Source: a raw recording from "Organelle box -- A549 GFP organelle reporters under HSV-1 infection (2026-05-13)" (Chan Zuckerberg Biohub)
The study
Live A549 human lung adenocarcinoma cells, each well carrying one of eight GFP-tagged organelle markers, are left uninfected or given mCherry-tagged herpes simplex virus 1 (HSV-1) at MOI 3, and imaged on a spinning-disk confocal every 3 h.

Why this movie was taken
It is one of 15 infected fields with the RPL36 marker; 8 uninfected fields (well A5) serve as controls. Nobody chose it for what it shows. Top left: GFP-RPL36, a marker for ribosomes, as a maximum projection that may not span the cells' whole depth. Top right: label-free phase, reconstructed from brightfield, one plane. Bottom left: the virus's mCherry, which fills infected cells, one plane. Bottom right: Hoechst (DNA), one plane. There are 8 frames, at 0 to 21 h after virus was added; 0.352 µm per pixel. Cells can move, divide or detach unseen between frames. Contrast is fixed, with gamma 0.7 for fluorescence, and the brightest parts can saturate. Bleaching, drift and focus are not corrected. Fields of one well may overlap and are not independent replicates.

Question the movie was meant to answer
Over 21 h after HSV-1 is added, what, if anything, changes in the ribosome marker, viral mCherry, DNA stain and cell shape, and when?

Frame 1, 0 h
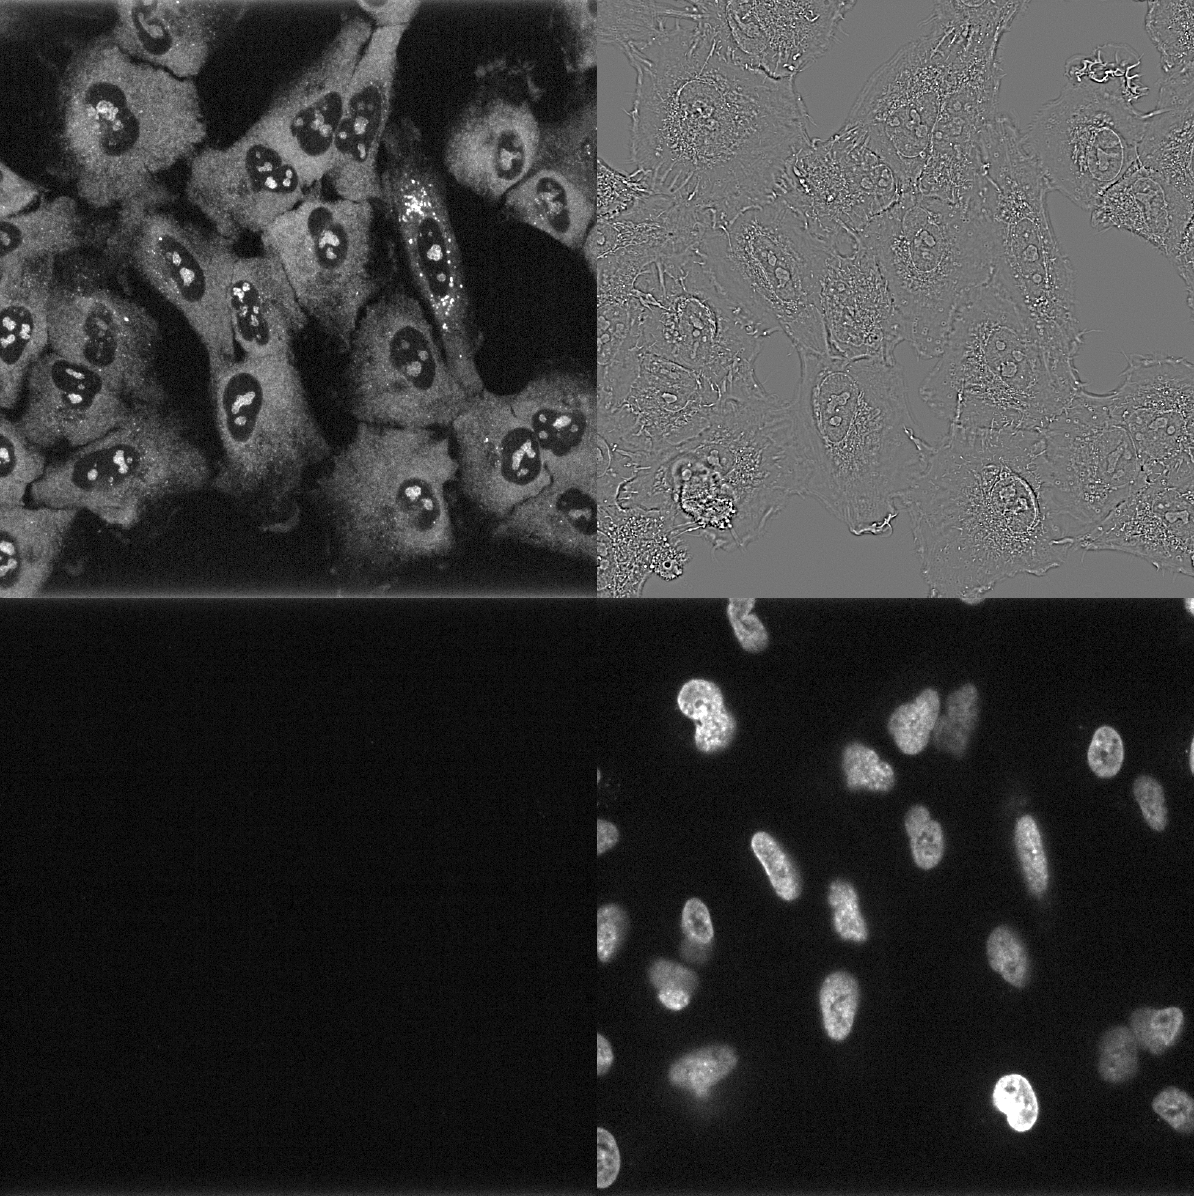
These A549 lung cancer cells are building ribosomes normally, and their two ribosome pools are both visible. RPL36 is a large-subunit protein made in the cytoplasm, imported into the nucleus and assembled with rRNA in nucleoli; finished subunits are exported to translate mRNA. Accordingly, GFP-RPL36 fills the cytoplasm and concentrates in several bright nucleolar bodies per nucleus, leaving the nucleoplasm dark. The tag cannot by itself separate assembled ribosomes from free protein.

HSV-1 will test this system because it replicates and transcribes its DNA in the nucleus yet depends entirely on host ribosomes for its proteins. In other work, its replication compartments expand, push host chromatin aside and disrupt nucleoli, while the virus degrades host mRNA.

At 0 h no viral mCherry rises above background, as expected before viral genes have been expressed; this does not show whether virions have already bound or entered. The cells are flat and spread, with thin edges and gaps between neighbours, and Hoechst shows mostly oval or lobed interphase nuclei with textured chromatin. The cells already differ: one elongated cell carries many bright cytoplasmic RPL36 puncta, possibly aggregated tagged protein or lysosomal material, and another nucleus stains much more strongly for DNA. Neither can be credited to viral replication this early.

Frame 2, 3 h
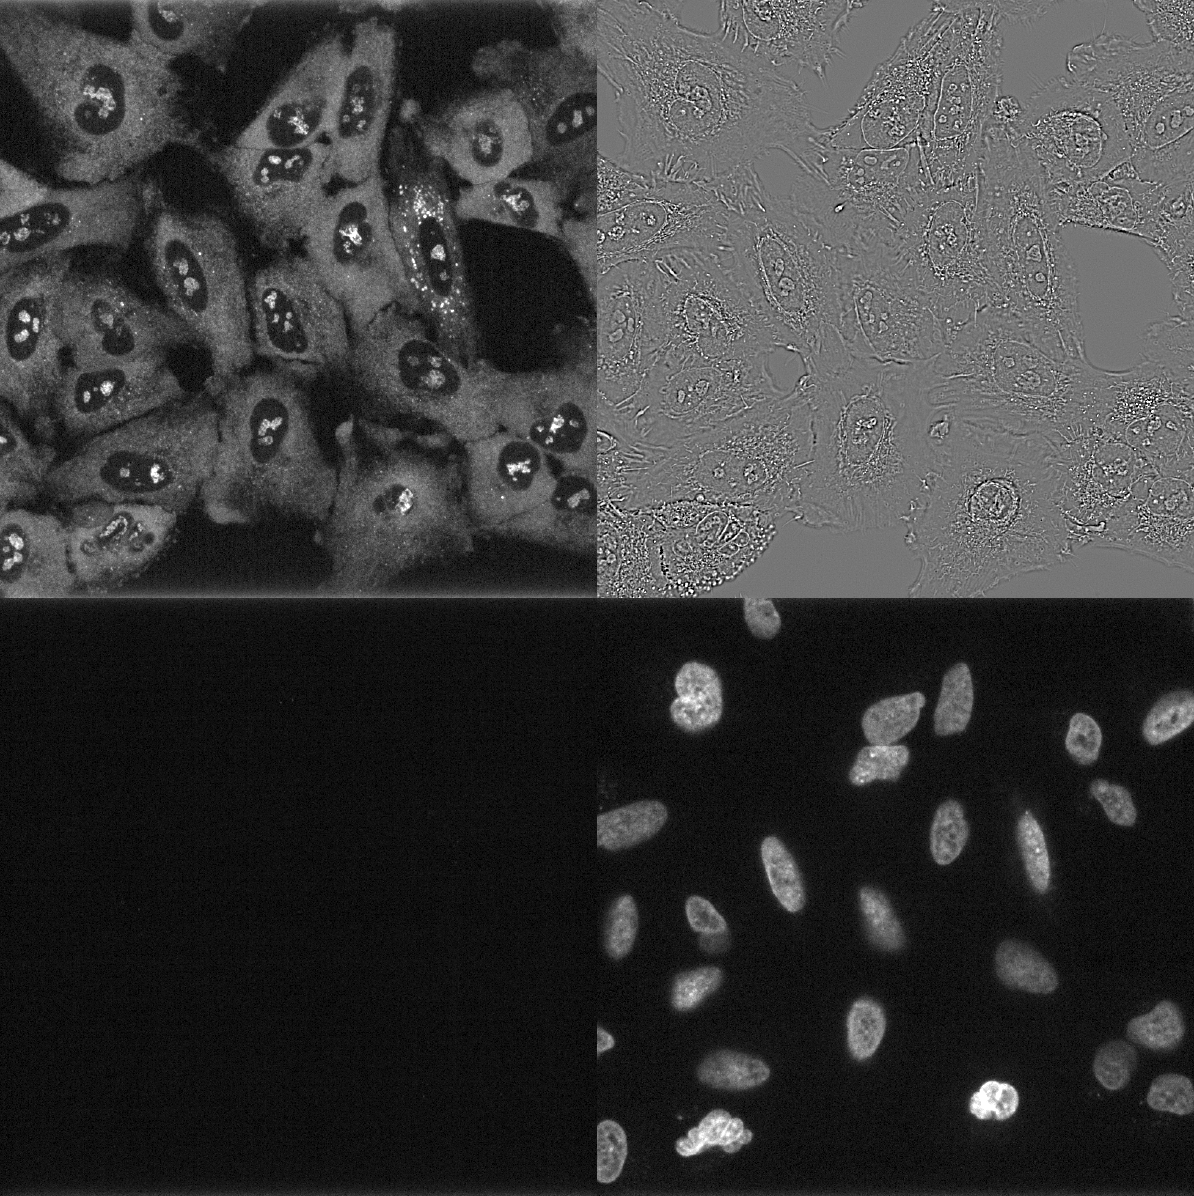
The cells are still crawling, spreading and keeping their two ribosome pools, with no sign yet that the virus has taken over. Viral mCherry remains at background. At 3 h, this fits entry or the first viral gene expression with too little mature reporter to detect, so infection cannot be excluded in any cell. RPL36 still marks several discrete nucleoli against dark nucleoplasm and fills the cytoplasm. Some nucleoli look more irregular, but similar shapes existed at 0 h, and most nuclei keep their textured interphase chromatin.

Two nuclei stand apart. The strongly DNA-stained one has become smaller and more lobed, while its cell stays spread with a compact RPL36-rich nucleolar body. Near the lower edge, another bright, multilobed nucleus is now in view, inside a very granular cell. Both probably reflect stress or an abnormal division; early death is possible, but neither cell has rounded up or fragmented. The elongated cell retains its puncta, supporting a pre-existing difference.

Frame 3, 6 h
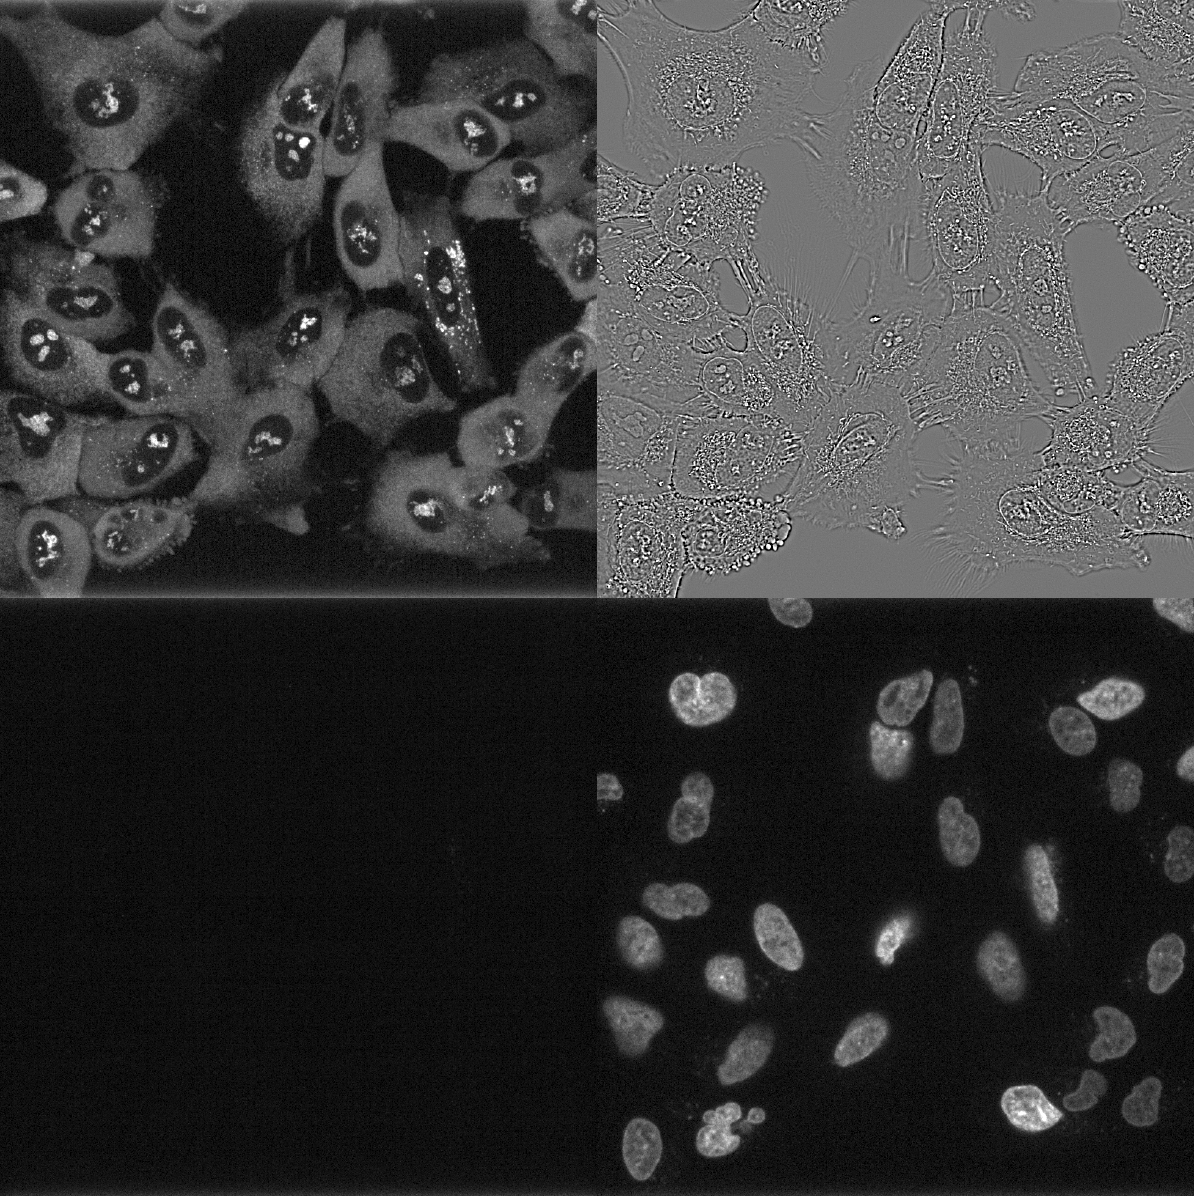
The cells have begun to contract and pull apart but still keep their ribosome factories, and no cell is yet making detectable viral reporter. The area they cover falls from about 82% to 73%, widening the gap in the middle of the field and leaving fine retraction fibres; some cells, including one in the left part of the field, have scalloped, beaded edges. Two uninfected fields imaged the same way go on spreading over these hours, so ordinary migration or imaging stress alone is an unlikely cause. Early HSV-1 cytopathic effect probably contributes, although a single beaded cell can also be found without virus.

RPL36 still marks bright, often irregular nucleoli within dark nucleoplasm, so neither nucleolar dispersal nor a general loss of cytoplasmic ribosomes is evident. With diffuse viral mCherry at background, infection may be at an early stage or too weak to detect.

The strongly DNA-stained nucleus of the spread cell, if it is the same one, is now larger and smoother, which argues against my earlier suggestion of early death. The multilobed nucleus near the lower edge now has separate small lobes inside a more contracted cell, supporting abnormal division or damage. A central nucleus has become smaller and brighter in Hoechst, perhaps from condensation or a tilt through the focal plane.

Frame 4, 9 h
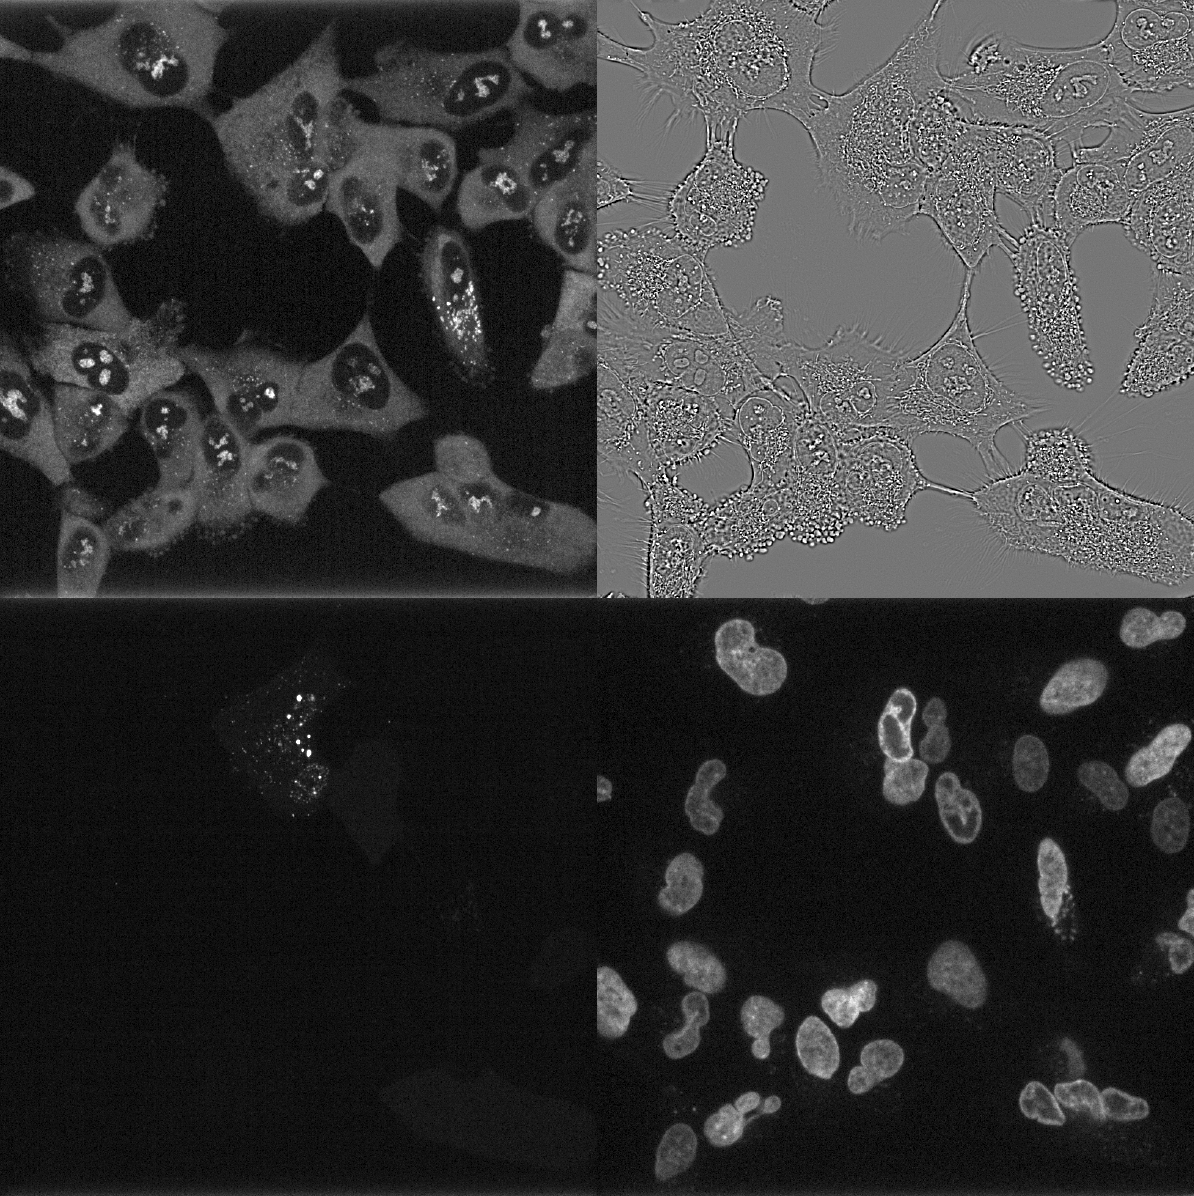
HSV-1 has now visibly taken over some nuclei. Viral mCherry first appears in one upper-central cell, mostly as puncta, and faintly and diffusely in its neighbour, in a lower-right cell group and near the right edge. In these places several nuclei have hollowed out: Hoechst-stained chromatin is pressed into a rim with internal strands. Replication compartments probably occupy the cleared space, though no marker shows them here. That strong margination accompanies such weak reporter suggests mCherry lags nuclear infection.

Ribosome production machinery is not yet broadly dismantled. RPL36 remains nucleolar even in altered nuclei, but forms a stretched streak in the upper-central one, and the lower-right nucleoplasm stands out less from the cytoplasm. Three rimmed nuclei there share a continuous RPL36 and mCherry area, so those cells may have fused or simply overlap.

Contraction continues, with the covered area down to about 59%, and many mCherry-negative cells now have lobed or dumbbell nuclei and beaded edges. Neither feature proves infection in a given cell, but lobed nuclei have become common here and not in the uninfected fields, so some of these cells are probably infected ahead of detectable reporter. The elongated cell has contracted; its puncta, at most barely detectable in mCherry before, are now clearer there and in Hoechst, favouring lysosomal or autofluorescent material.

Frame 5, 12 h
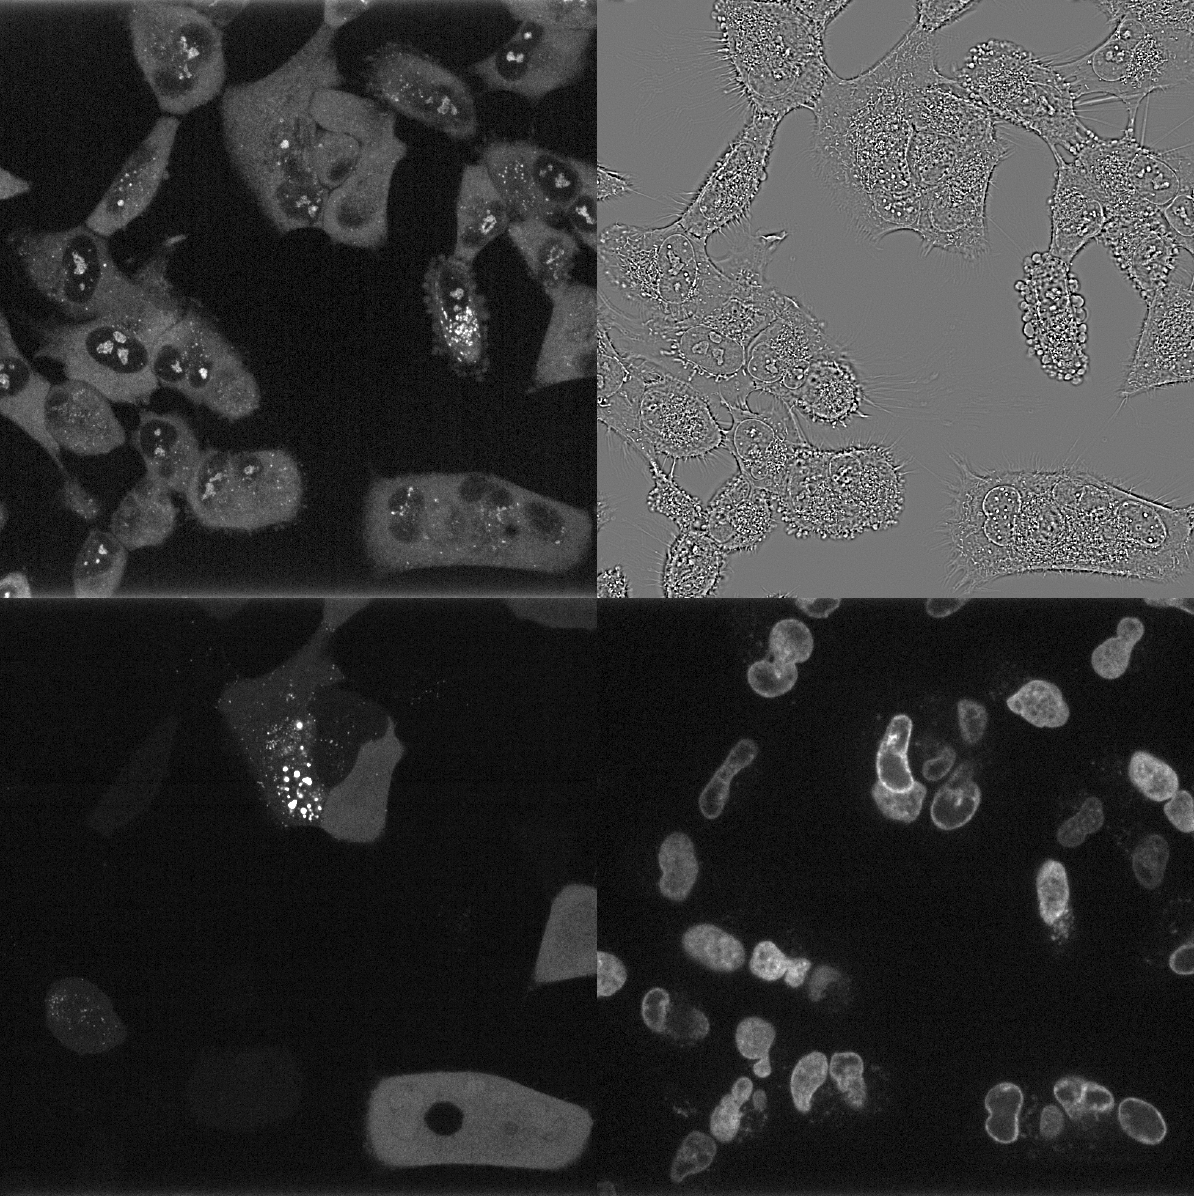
HSV-1 gene expression is accelerating, and nucleolar disruption now tracks it. The lower-right group has gone from faint to strong mCherry spread almost evenly around several rimmed nuclei, favouring fusion over the overlap I considered earlier. A round compartment there excludes mCherry but contains RPL36 and a small, dim nucleus: probably the small neighbouring cell, now overlapped or engulfed without mixing cytoplasm.

In this group and the upper-central cells, RPL36 has largely left its compact nucleoli, leaving small spots or nearly empty nuclei, while the cytoplasmic signal persists. Replication compartments probably displace nucleoli and rRNA output may fall, yet the existing ribosomes can still serve viral translation; neither activity is measured here.

Infection remains uneven. Weak mCherry newly marks cells on the left and in the lower middle, the left-hand ones with hollowed nuclei, while many mCherry-negative cells keep bright nucleoli. The puncta-filled elongated cell now blebs strongly without clear diffuse mCherry, so its stress cannot be assigned to infection.

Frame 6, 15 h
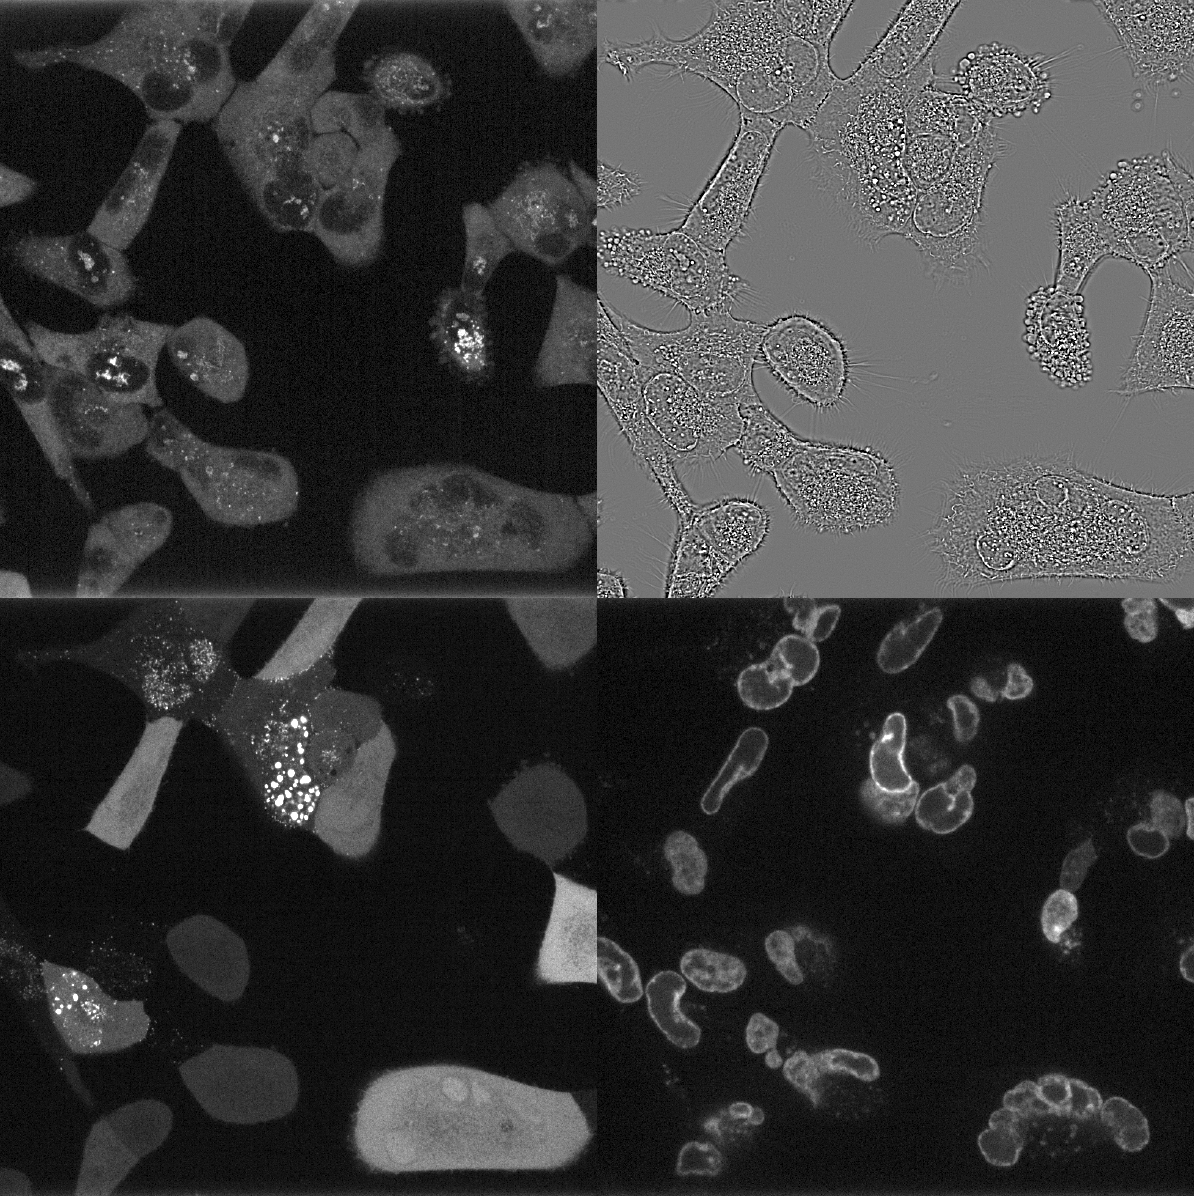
HSV-1 is now expressing its reporter in most of these cells, and loss of nucleolar organisation follows into newly positive ones. The narrow bridging cell on the left goes from barely detectable to strong mCherry within 3 h. The upper-left cell's two-lobed nucleus swells by roughly 30% in area, hollows out to a Hoechst rim and keeps only small RPL36 spots. The lower-middle cell also loses its large nucleoli. Left-hand cells with little diffuse mCherry still hold bright ones. Cytoplasmic RPL36 persists throughout, so viral protein can accumulate while ribosomes remain.

mCherry takes two forms: an even fill, and droplets or fine puncta. About 80–90% of the droplet signal lies over rimmed nuclei, more than their share of the cell, so it is probably nuclear. Viral assemblies or aggregates would fit: in other work, fluorescently tagged capsid protein VP26 can aggregate in nuclei [PMC3432071], though the tagged protein here is not identified.

The lower-right syncytium has gathered its nuclei into an arc around granular cytoplasm, and its mCherry-free compartment has gone, so that neighbour has probably fused or moved away. On the right, several cells that were separate at 12 h have given way to one beaded mass with weak, even mCherry and more than one nucleus, probably a second fusion. The upper-right blebbing cell has shrunk with a lobed nucleus but little mCherry, so its cause stays open.

